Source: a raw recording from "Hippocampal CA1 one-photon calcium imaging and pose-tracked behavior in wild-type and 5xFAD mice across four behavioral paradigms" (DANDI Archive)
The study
An open collection of miniscope recordings from dorsal hippocampal CA1 of freely moving mice in three open-field paradigms and a contextual fear task, made for asking how CA1 cells represent place, movement, objects and context across days, genotypes and treatments.

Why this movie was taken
One recording of many, not chosen for its content. Wild-type male mouse H01, 6 months old, no drug listed, explores a 44 x 44 cm arena with four fixed objects, day 3 of 4. Virally expressed GCaMP6s brightens as calcium rises in active neurons; imaging is through a GRIN lens. Left: fluorescence at fixed contrast. Right: local dF/F above each pixel's 30th percentile, diffuse background removed, black 0 to white +12.6%; field-wide changes show only on the left. The 59.52 s clip (169 frames, about 0.35 s apart, 7 raw frames averaged each) starts 485 s into the session; 2.22 µm per pixel. Authors' motion-corrected, lossily compressed video; no bleaching correction. Scored behaviour: object 4 at 0.0-2.6 s, object 3 at 3.7-8.9 s, object 1 at 32.3-34.4 s, object 2 at 49.7-50.5 s; rearing 16.2-17.3 and 18.6-19.5 s; fastest about 24-28 s (11-13 cm/s).

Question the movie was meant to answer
Which CA1 cells change their calcium signal, where and when, and does this relate to the mouse's position, movement or object visits?

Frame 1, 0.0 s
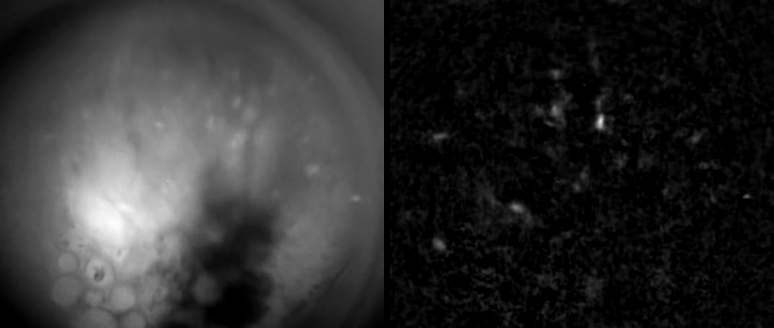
Pyramidal neurons of dorsal CA1 lie in a thin, densely packed sheet beneath the lens. They receive entorhinal and CA3 input on their dendrites and are held in check by local interneurons. When one fires, especially in a burst, calcium enters through voltage-gated channels and GCaMP6s brightens, then fades over a second or more, so each flash lags and outlasts the spikes. Most labelled cells are presumably these neurons, but the viral CAG promoter is not specific to them (in mouse cortex it labels mainly neurons and a few astrocytes, PMC12536318), so some sources could be interneurons or glia. In other work, many CA1 cells fire mainly in particular places, and some near objects. This clip asks whether such tuning appears as a wild-type mouse moves among four familiar objects.

At present, with the mouse scored at object 4, the network is sparsely active. One cell in the upper-central field has clearly raised calcium, with a fainter patch just above it that could be a neighbour or its own process. A weaker group lies beside it, and a few isolated cells glow near the diffusely bright region, while most of the field stays near baseline. That diffuse glow is probably out-of-focus labelled cells and neuropil, and the dark patch beside it probably blood or a vessel absorbing light, so silence there is uninformative. One frame cannot show whether these signals are rising or decaying, or tied to the object.

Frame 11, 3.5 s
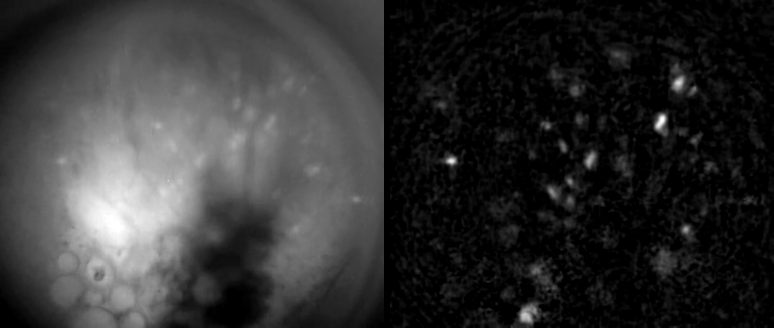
The active set of CA1 cells turns over as the mouse leaves object 4 and nears object 3. The upper-central cell peaks at about 0.7 s and is nearly dark by 2.5 s, consistent with a short burst followed by calcium clearance and slow GCaMP6s decay. The patch above it starts fainter, catches up, then outlasts it slightly. That favours a second, co-active neighbour, though a process of the same cell remains possible.

From about 2.5 s, different cells rise, gradually until 3.2 s and then steeply at 3.5 s: two in the upper right, one far left, and a loose central group, with weaker ones elsewhere. The signal at the lower edge, beside the round bodies, may partly reflect tissue movement.

The far-left, upper-right and first central cells are already rising by 3.2 s, after object 4 contact ends (2.6 s) and before object 3 contact is scored (3.7 s). Contact with object 3 therefore cannot have started them, though the rest of the central group appears only in the frame that also spans contact onset. The mouse is speeding up (about 9 cm/s over 2-4 s) and enters the centre of the arena at 3.3 s, so position, approach or movement could be the trigger, as could a spontaneous population burst. One passage cannot separate these.

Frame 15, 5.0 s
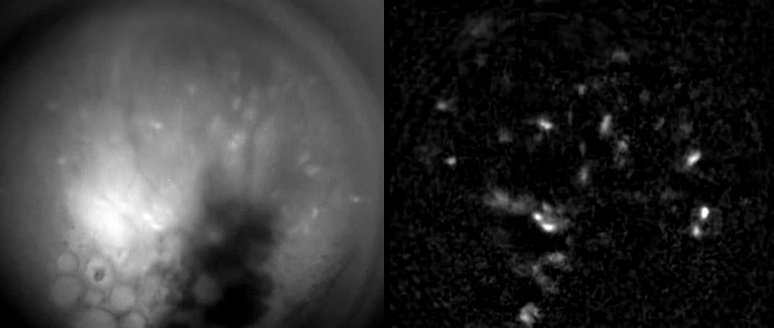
While the mouse stays at object 3, the active CA1 population keeps turning over. The brightest upper-right cell peaks near 3.9 s and, with its neighbour above, is nearly dark by 5.0 s, which suggests brief firing that stopped. A cell lower on the right begins rising at 3.9-4.3 s and stays bright. Below it another brightens from 4.6 s, joined by a close neighbour at 5.0 s. Beside the diffuse bright region, two adjacent spots flare most sharply between 4.6 and 5.0 s, and are now clear in the raw fluorescence. Other cells stay in place and fixed structures keep their sharpness, so these are new activations rather than tissue sliding or refocusing.

These later rises follow contact onset (3.7 s), so object-related firing is possible. But cells drop out and join within the same visit, so contact is not driving one fixed group; changing position, head direction or internally generated sequences are equally plausible.

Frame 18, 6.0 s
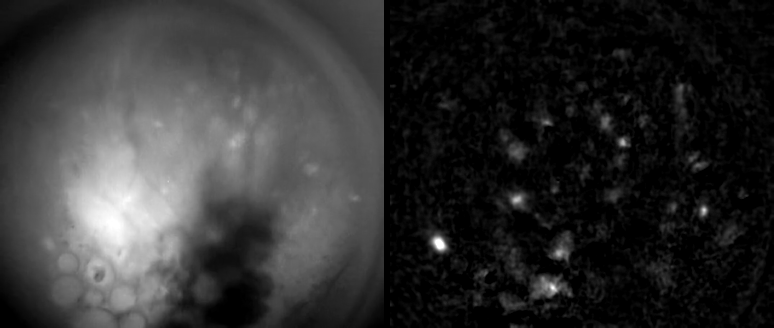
The active CA1 set turns over again while the mouse stays at object 3. A cell at the left edge of the field, just above the round bodies, goes from undetectable at 5.0 s to bright by 5.7 s and holds at 6.0 s. It is compact and also faintly visible in the raw fluorescence, so a burst with calcium still raised is the likeliest cause. Within the diffuse bright region, a broad glow gives way to one compact spot, probably a cell becoming active beneath neuropil or out-of-focus signal.

Meanwhile, the pair beside that region decays over about a second. The lower spot fades first, the upper still holds roughly two thirds of its raw peak at 5.7 s, and both are nearly gone by 6.0 s; the right-hand and upper-central cells dim over the same period. The round bodies' outlines appear in the dF/F at 5.7 s, but they do so while the whole field is a little brighter, and fixed structures neither shift nor blur further. The pair's flare is therefore more likely a brief burst in two neighbours, followed by calcium clearance, than a passing change of focus. Contact with object 3 continues throughout, so it alone cannot explain this turnover.

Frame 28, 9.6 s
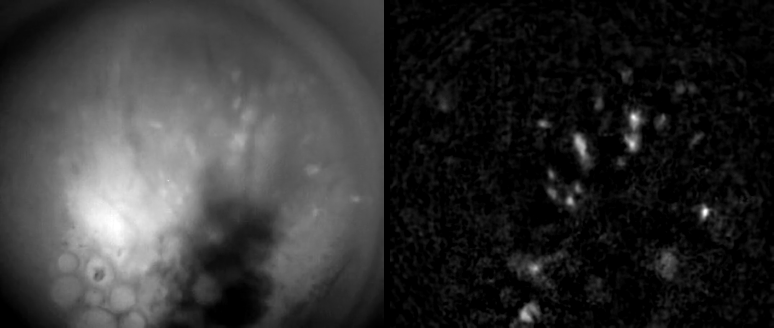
CA1 activity thins to a lull near 7.8 s, then rebuilds with a largely different set of cells, starting before the mouse leaves object 3. Two upper-central cells brighten by 6.7 s and are dark by 7.8 s. The left-edge cell dims gradually and disappears only at 9.6 s, as expected for calcium clearance after a burst, perhaps with some continued firing. Because it stays bright through the lull, a field-wide loss of focus is unlikely.

A central cell rises by 8.5 s and a second below it by 8.9 s. The right-hand cell dims at 7.8 s and recovers by 8.9 s, while one upper-central cell flashes again, so individual cells can fire repeatedly during one visit. By 9.6 s, after contact ends (8.9 s), a central cluster and an upper-right pair join, a little like the earlier departure from object 4. Leaving or movement may contribute, but two departures prove little, and the lower-edge signal may be tissue motion.

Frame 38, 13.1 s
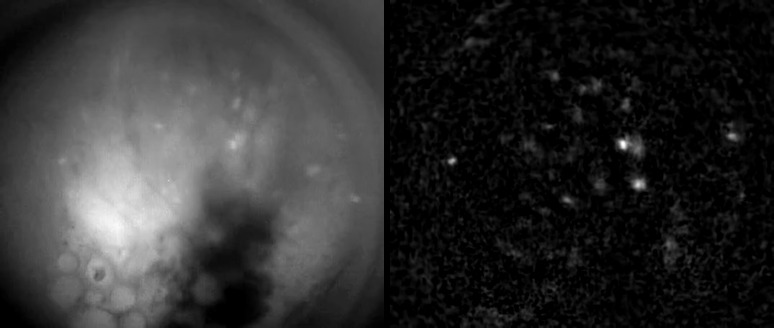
With no object contact scored, CA1 activity passes from one local group to another, so contact is not needed for strong firing. The central cluster stays bright until 11.3 s and has largely faded by 12.4 s. Its spots are joined by thin bright strands and fade nearly together, so some may be processes of one neuron rather than separate cells.

In the upper-right pair, the upper member fades while the lower climbs to a peak at 11.3 s, clear in the raw fluorescence, probably from renewed bursting. By 12.0 s that site resolves into two side-by-side sources; the right one then fades first, favouring two neighbouring neurons. At 13.1 s a cell below them and another far right brighten.

The far-left cell that fired near 3.5 s flares again at 11.0-11.3 s, falls to 12.0 s, returns at 12.4 s and then falls again. The two falls are about equally fast, losing half the signal in roughly half a second, and fixed structures stay sharp between them. Two bursts, each followed by this cell's ordinary calcium decay, therefore explain the dip better than a focus shift. The mouse crosses from the centre to the wall at 12.1 s, between its two peaks, so place or movement tuning remains possible, but one crossing tests neither.

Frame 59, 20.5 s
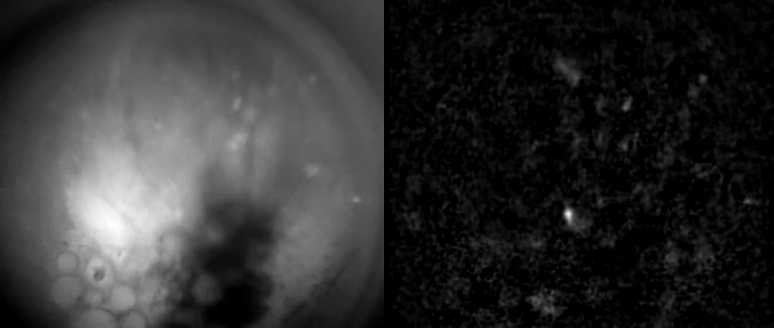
CA1 firing passes through several brief bursts, gathers into a local group during the first rear, then thins almost to silence. At 13.5 s a central neuron flares, the strongest signal of this stretch and clear in the raw fluorescence, with a thin curved tail that is probably a process. It loses half its signal in about a second and is nearly dark by 15.6 s, fitting a short burst. The cell below the earlier pair dims, then is brightest at 15.2-15.6 s, so it probably fired again.

At 17.0 s, during the first rear (16.2-17.3 s), many upper-central spots are raised together, along with broader glows in the lower right; the brightest appears only at 17.0 s and peaks near 17.4 s. Some upper-central cells were already active at 15.6 s, before rearing began. Activity then collapses to its lowest by 18.4 s, just before the second rear (18.6-19.5 s), and stays there through it, so rearing alone does not recruit this group and the second rear did not silence it. The mouse stays in a corner from 16.1 to 20.4 s at 3-4 cm/s, and staying put may contribute. One upper-right cell remains visible from 17.0 to 20.5 s, arguing against complete loss of focus. From 20.2 s one different cell beside the diffuse bright region stands out.

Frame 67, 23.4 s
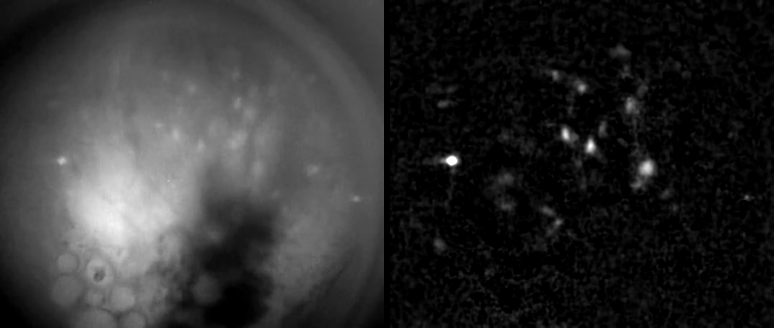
CA1 emerges from the lull as cells join one after another, with no object contact scored, after rearing and before the fastest running (about 24-28 s). The cell beside the diffuse bright region fades by 21.6 s. At the upper margin of the dark patch, the same neuron that fired at 15.2-15.6 s begins brightening at 20.9 s, stays strong from 21.3 to 22.3 s, then dims by 23.0 s. As it fades, a source about 37 µm above it becomes bright by 23.4 s; the older one remains faintly visible below, favouring a neighbouring neuron over tissue sliding.

The far-left cell, undetectable at 20.9 s, is intense by 22.0 s and remains so, clear in the raw fluorescence; repeated bursting probably sustains its calcium. Of two central neighbours, one brightens first (peak 22.3 s), the other follows (23.0 s), and upper-central cells join later.

Recruitment begins as the mouse leaves one corner (20.4 s), crosses the centre and reaches a corner again (21.4 s). The stepwise order fits place-related or internally generated sequences. Starting to move may contribute, but the rise precedes the scored fastest period, so peak speed is not required.

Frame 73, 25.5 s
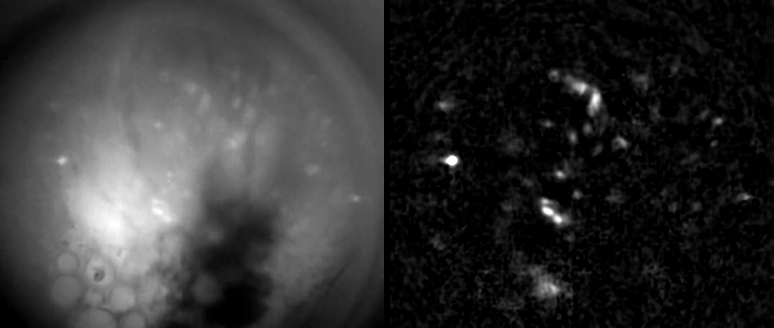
CA1 firing passes to a new set of cells as the mouse enters its fastest scored running, with no object contact. The source above the dark patch is nearly gone by 24.4 s, and the two central neighbours fade as weaker spots appear around them. To their right a cell that was bright near 12-13 s rises again by 24.1 s and outlasts them. Beside the diffuse bright region, a cell flares at 24.4 s and peaks at 24.8 s, clear in the raw fluorescence. By 25.5 s it has dimmed and two adjoining spots just below it are bright. A companion cell keeps its position, so this looks like neighbouring neurons bursting in succession rather than tissue sliding.

The far-left cell fades over about a second to 24.8 s and jumps back at 25.2 s, when a lower-edge glow also appears. Fixed structures are only slightly softer then, so calcium clearance followed by a fresh burst is likelier than a focus shift. The upper-central arc that brightens abruptly at 25.5 s could be joint firing or one cell's processes.

The number of raised sites grows from about 9 at 23.4 s to 14 at 25.5 s, so activity builds with running. But cells also drop out, so speed does not simply drive each cell harder; changing position along the wall is a plausible further cause.

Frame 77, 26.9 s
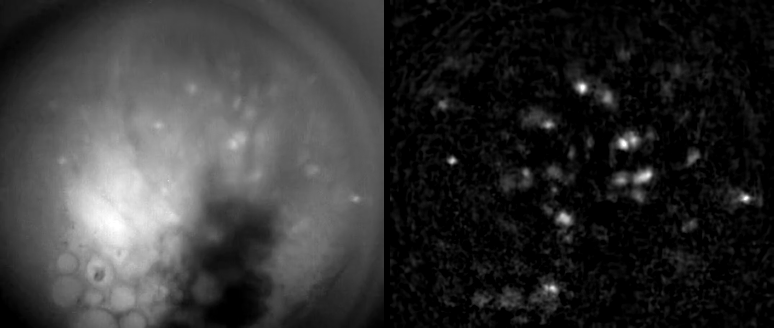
CA1 firing hands over again during the fastest scored running. The far-left cell holds its calcium until 26.2 s, then dims steeply. The neighbours beside the diffuse bright region stay bright to 25.9 s and fade by 26.6 s, leaving one source at their lower end that strengthens slightly at 26.9 s. The upper-central arc breaks up: its right limb fades while its upper spot persists and brightens, which favours at least two sources over the single-cell reading I had allowed.

To their right, the cell raised since 24.1 s strengthens and gains a bright neighbour at 26.9 s, clear in the raw fluorescence, and a group at the dark patch's upper margin rises sharply in the same frame. A far-right cell climbs more gradually, probably through repeated spiking.

At 26.9 s the whole field also brightens by about 5%, with broad glows and signal around the round bodies. Fixed structures neither blur nor shift, so a focus change is not the likely cause; out-of-focus cells and neuropil joining the burst could be, or a change in blood volume. The mouse runs throughout but crosses the centre from 25.6 to 27.3 s, so movement may raise overall activity while changing position or an internal sequence decides which cells take part.

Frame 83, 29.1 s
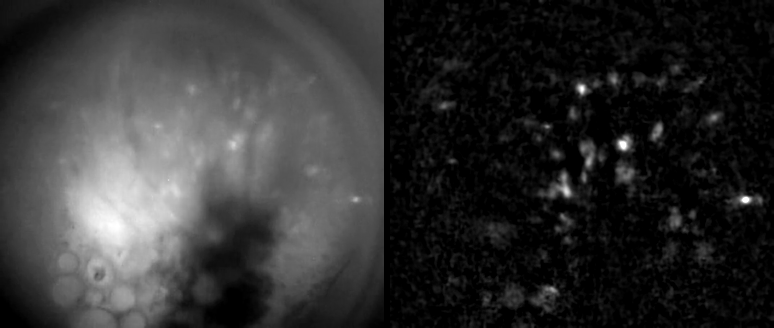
CA1 keeps a few cells strongly active as the fastest running ends near 28 s, while others join and drop out around them. In the adjacent upper-central pair, the left neuron intensifies to about 28.3 s and then begins to dim, consistent with prolonged bursting; its partner stays much weaker and becomes hard to separate from the left cell's glow. At the dark patch's upper margin, signal passes from the right spot to the left across a linking strand, then decays by 29.1 s, as expected for real calcium, though the strand could be one neuron's process.

Beside the diffuse bright region, several neighbours join from 27.3 s and fade by 29.1 s. The far-right cell stays bright, so its firing is probably sustained. A lower-right source peaks at 28.3 s and drops quickly. New elongated central signals appear at 29.1 s with fixed structures in place, so further cells are probably starting to fire.

The number of raised sites peaks near 18 around 27.6 s and is still about 14 at 28.7 s. Slowing therefore neither silences nor recruits the population uniformly, though slow GCaMP6s decay would hide a quick drop in spiking; changing place remains plausible.

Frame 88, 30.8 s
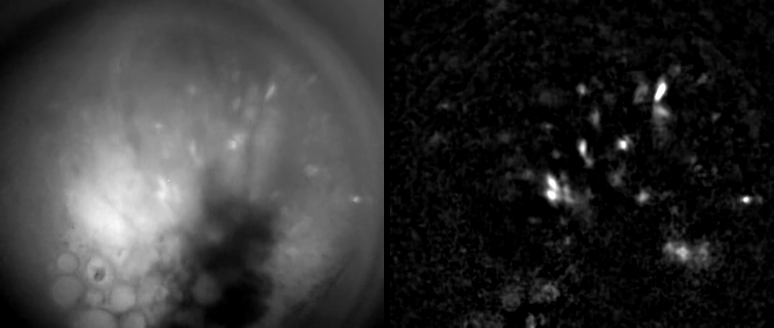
CA1 firing keeps moving between cells after the fastest running, with object 1 contact still unscored (it begins at 32.3 s). The elongated central signals resolve by 29.8 s into two adjoining sources that hold their place, the lower fading first, which favours two neighbouring neurons. Above them, a neuron brightens from 29.8 s, peaks near 30.1 s with a thin tail, probably a process, then fades, as after a short burst. A broad glow over the dark patch's upper margin follows similar timing and is probably an out-of-focus cell.

Beside the diffuse bright region, one source peaks around 29.4 s and declines. At 30.8 s two compact spots appear next to its faint remnant while nearby cells stay fixed, favouring neighbouring neurons. An upper-right cell also flares abruptly, clear in the raw fluorescence, while a lower-right group builds gradually.

The far-right cell stays active throughout. Approach to object 1 could contribute to the new firing, but contact cannot; place or internal sequences remain possible.

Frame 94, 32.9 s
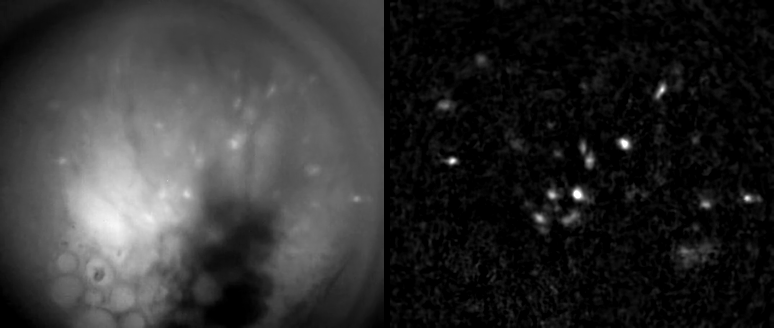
CA1 firing passes to a new set of cells just before the mouse reaches object 1, where contact is scored from 32.3 s. The upper-right neuron peaks near 31.2 s and decays gradually, while the source below it fades sooner, consistent with a burst followed by calcium clearance. Beside the diffuse bright region, the two spots weaken as a source to their right goes from faint at 31.9 s to intense by 32.2 s. The original spots stay in place, so this is probably a neighbouring neuron, clear in the raw fluorescence.

The far-left cell and a central pair also rise at 31.9 s, peak near 32.2 s and then dim. These rises begin before contact, and GCaMP6s lags spiking, so touching the object cannot have started them; approach, place or an internal sequence could have.

One persistent central cell rebrightens by 32.9 s, after contact begins. A right-hand source is first seen in the frame that spans contact onset (32.2 s) and peaks at 32.6 s, so with the indicator's lag its firing probably began at or just before contact. Either could be object-related, but one visit cannot show it. The far-right cell remains active across the transition.

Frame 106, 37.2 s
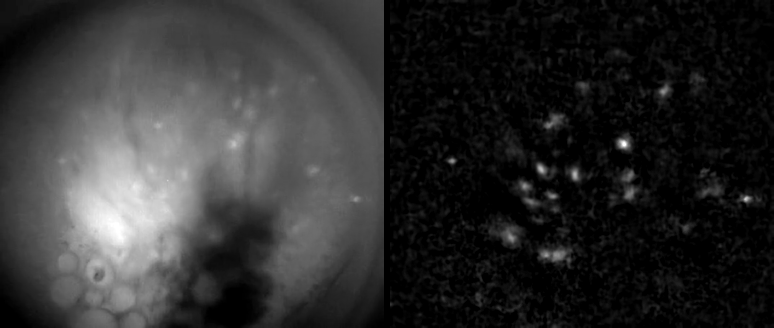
CA1 activity splits between a few cells that stay active and many brief ones, through the rest of object 1 contact (to 34.4 s) and after it. The persistent central neuron holds strong calcium throughout, outlasting contact, so touching the object is not what sustains it; repeated spiking probably does. The source beside the diffuse bright region fades by 34.4 s, as does the right-hand candidate for an object response, already gone by 33.7 s. A central cell rises at 34.4 s, as contact is ending, beside a close right-hand neighbour; the neighbour fades while it strengthens to 35.8 s.

In the upper right, a round source becomes intense at 33.7-34.4 s and fades after contact. It lies about 12 µm from the slanted cell that fired at 31-33 s, and the flare at 36.1 s is again a slanted shape, centred lower, so these are probably overlapping neighbours rather than one cell. The round one's timing is compatible with an object or place response, seen once.

A pair below the persistent cell also flares at 36.1-36.5 s, while the central cell decays smoothly over about 1.5 s and its neighbour returns by 37.2 s. Fixed structures stay sharp, so these look like real firing changes. The mouse enters the centre of the arena at 36.0 s, so changing place could drive them, as could internal sequences.

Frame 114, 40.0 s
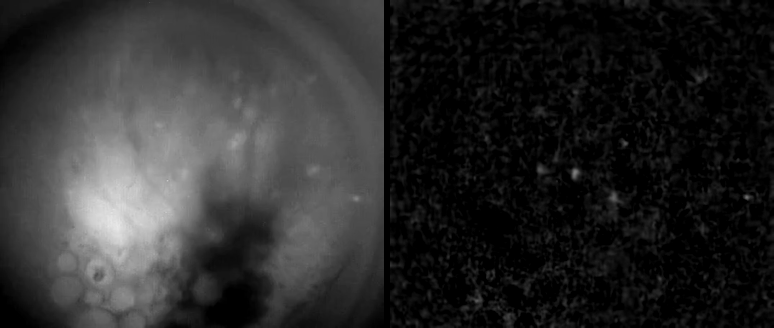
CA1 narrows from many active cells to two dominant central neurons, then falls into another lull, with no object contact or rearing scored. The two peak in sequence: the left is already intense at 37.6 s, the right strongest at 38.3-38.6 s. Both are clear in the raw fluorescence and fade together after 39.0 s, with the right outlasting the left, as expected for staggered bursts followed by calcium clearance.

The persistent central cell, bright through object 1 contact, dims over nearly 3 s, so its sustained firing has probably stopped. Below it, signal passes from one source to a left-hand neighbour that lingers at 40.0 s, favouring separate cells. The groups beside the diffuse bright region and dark patch fade earlier.

The far-right cell is back near its resting level. Whole-field fluorescence falls by about 7% between 37.9 and 40.0 s while fixed structures stay sharp, so the lull is not loss of focus; the diffuse signal probably quietens with the cells. The mouse leaves the centre at 39.2 s and moves slowly (2-3 cm/s). Fewer driving inputs, stronger inhibition, slower movement or leaving these cells' preferred places could each explain the lull.

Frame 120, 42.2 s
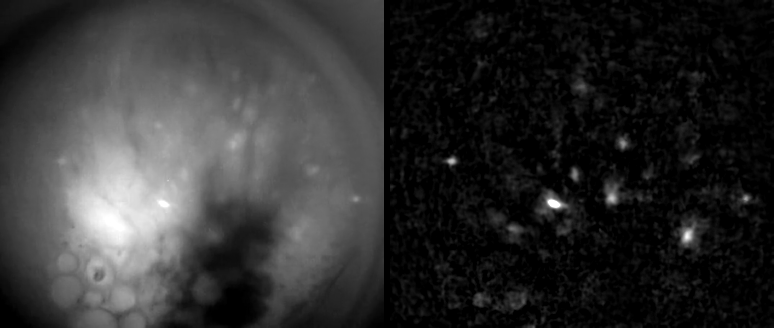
CA1 stays nearly quiet for about 1.5 s, then several separated cells join in under a second. During the lull, one central neuron still glowing at 40.0 s climbs gradually to its brightest around 41.1-41.5 s, so it was not merely clearing old calcium but probably fired again, before dimming as the others join. The far-left cell leads the recovery, faint at 41.5 s and bright by 41.8 s. The source at the dark patch's upper margin strengthens at 41.8 s, with a blurred extension that may be neuropil or an out-of-focus neighbour.

Beside the diffuse bright region, a compact neuron goes from weak at 41.8 s to intense at 42.2 s, clear in the raw fluorescence, as expected for a strong burst. A lower-right cell also appears by 42.2 s, and the central neuron that was active through object 1 contact returns. The whole field brightens by about 6%, including the diffuse region and round bodies, while fixed structures soften only marginally, so shared neuropil or out-of-focus activity is a likelier source than refocusing.

No object contact or rearing is scored, so neither is needed to end a lull. The mouse leaves the centre for the wall at 41.4 s; a new place, renewed shared input or movement could each contribute.

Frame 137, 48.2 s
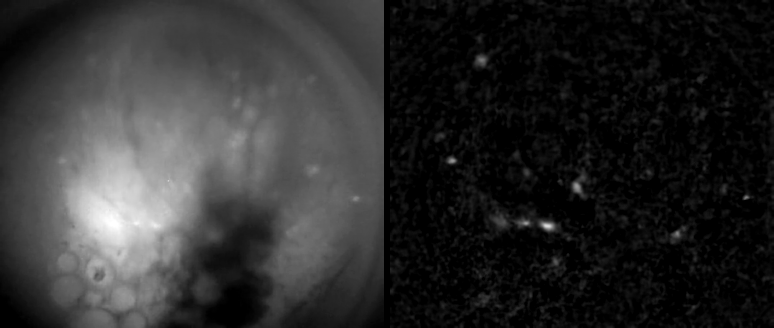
CA1 combines two long-lasting responses at the edges of the field with rapid turnover between neighbours in the middle, before the mouse is scored at object 2 (49.7 s). The far-left cell keeps its calcium high for about 5 s with two peaks, near 42.9 and 45.7-46.1 s, and is weak by 48.2 s. The far-right cell strengthens to about 45.3 s, then declines earlier. Both probably fire repeatedly. A neighbour above the far-left cell flares only near 44.3 s.

Beside the diffuse bright region, the intense neuron of 42.2 s fades over about 1.5 s, as after a burst, while an adjoining neuron brightens at 42.5-42.9 s and lasts to about 45 s. Nearby sources take turns until, at 46.4 s, one lower down flares; it peaks at 46.8 s and persists weakly at 48.2 s as a spot to its right brightens, favouring two neurons. On the lower right, a flare from 45.7 s lies about 22 µm left of the 42.2 s source, so it is probably a neighbour rather than renewed firing.

Object 2 contact cannot have triggered these changes. The mouse is by the wall throughout, so that zone alone does not fix which cells fire; approach, exact place or internal sequences remain possible.

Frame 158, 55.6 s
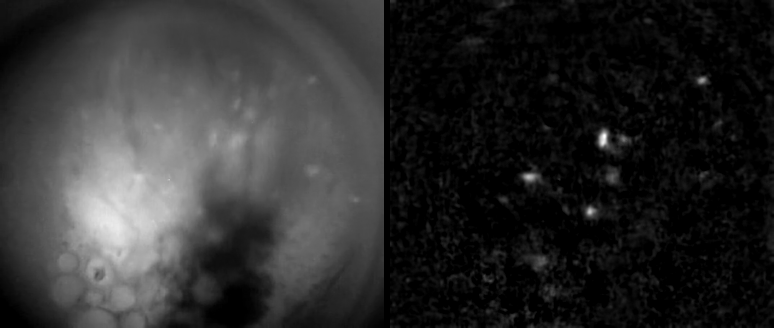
CA1 sustains a left-sided response through the object 2 visit (49.7-50.5 s), then hands activity to upper-central and upper-right cells after the mouse leaves. The far-left cell, weak at 48.2 s, is bright again by 48.9-49.2 s, at least half a second before contact; it is still bright at 51.7 s and gone by 53.1 s. Contact cannot have started this firing, though approach could have, and slow GCaMP6s decay may explain part of the tail. The cell also fired earlier with no object, which weakens an object-2-specific reading.

A cell beside the diffuse bright region peaks at 51.0 s, and by 51.7 s several others join, as the mouse speeds up (about 7 cm/s) and moves from the wall into the centre at 51.0 s. One upper-central site stays active through 54.6 s, clear in the raw fluorescence and at times split into two adjoining sources. It dims by 55.6 s, when a source above it stands out. An upper-right cell outlasts its neighbours. At the dark patch's margin, one spot fades as the spot to its right brightens, favouring neighbouring neurons. Signal around the round bodies is probably partly motion.

This resembles earlier turnover after leaving objects, but departure, faster movement, new place and internal sequences remain inseparable.

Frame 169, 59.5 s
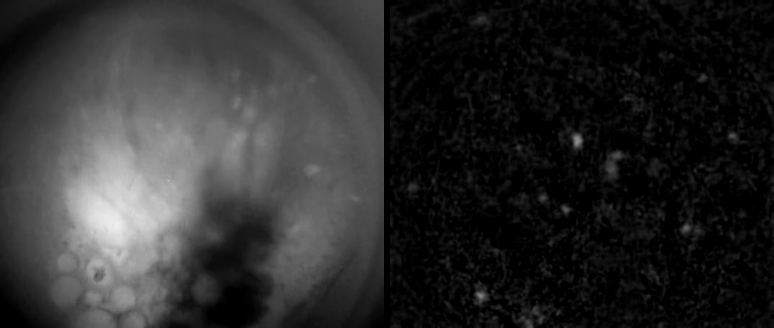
CA1 hands activity from neighbour to neighbour as it settles to a weaker level, with no object contact scored. The upper-central source of 55.6 s fades by 56.3 s, and a neuron to its left is bright from 57.0 to 58.1 s. At the dark patch's margin, the right-hand spot dims while a separate one to its left appears by 56.3 s and persists weakly. Between these groups, one cell peaks near 56.3 s and fades as a source just above it rises at 58.1 s. The cell beside the diffuse bright region declines smoothly over about 2 s, as expected for calcium clearance.

The left upper-central neuron decays to 58.8 s and climbs again by 59.5 s, while the source to its right does not dip with it and fixed structures stay sharp. Its return is therefore probably renewed firing rather than refocusing, and the weak lower-right pair that rises and falls smoothly around 58.8 s is probably calcium too.

Activity thins although the mouse stays in the centre, where it now moves only 1-2 cm/s, so being in that zone does not by itself keep the population active. Over the whole minute, activity turned over with or without objects, rearing or fast running. That fits place-related or internally generated sequences, but without the mouse's exact path and repeated visits, neither is shown.

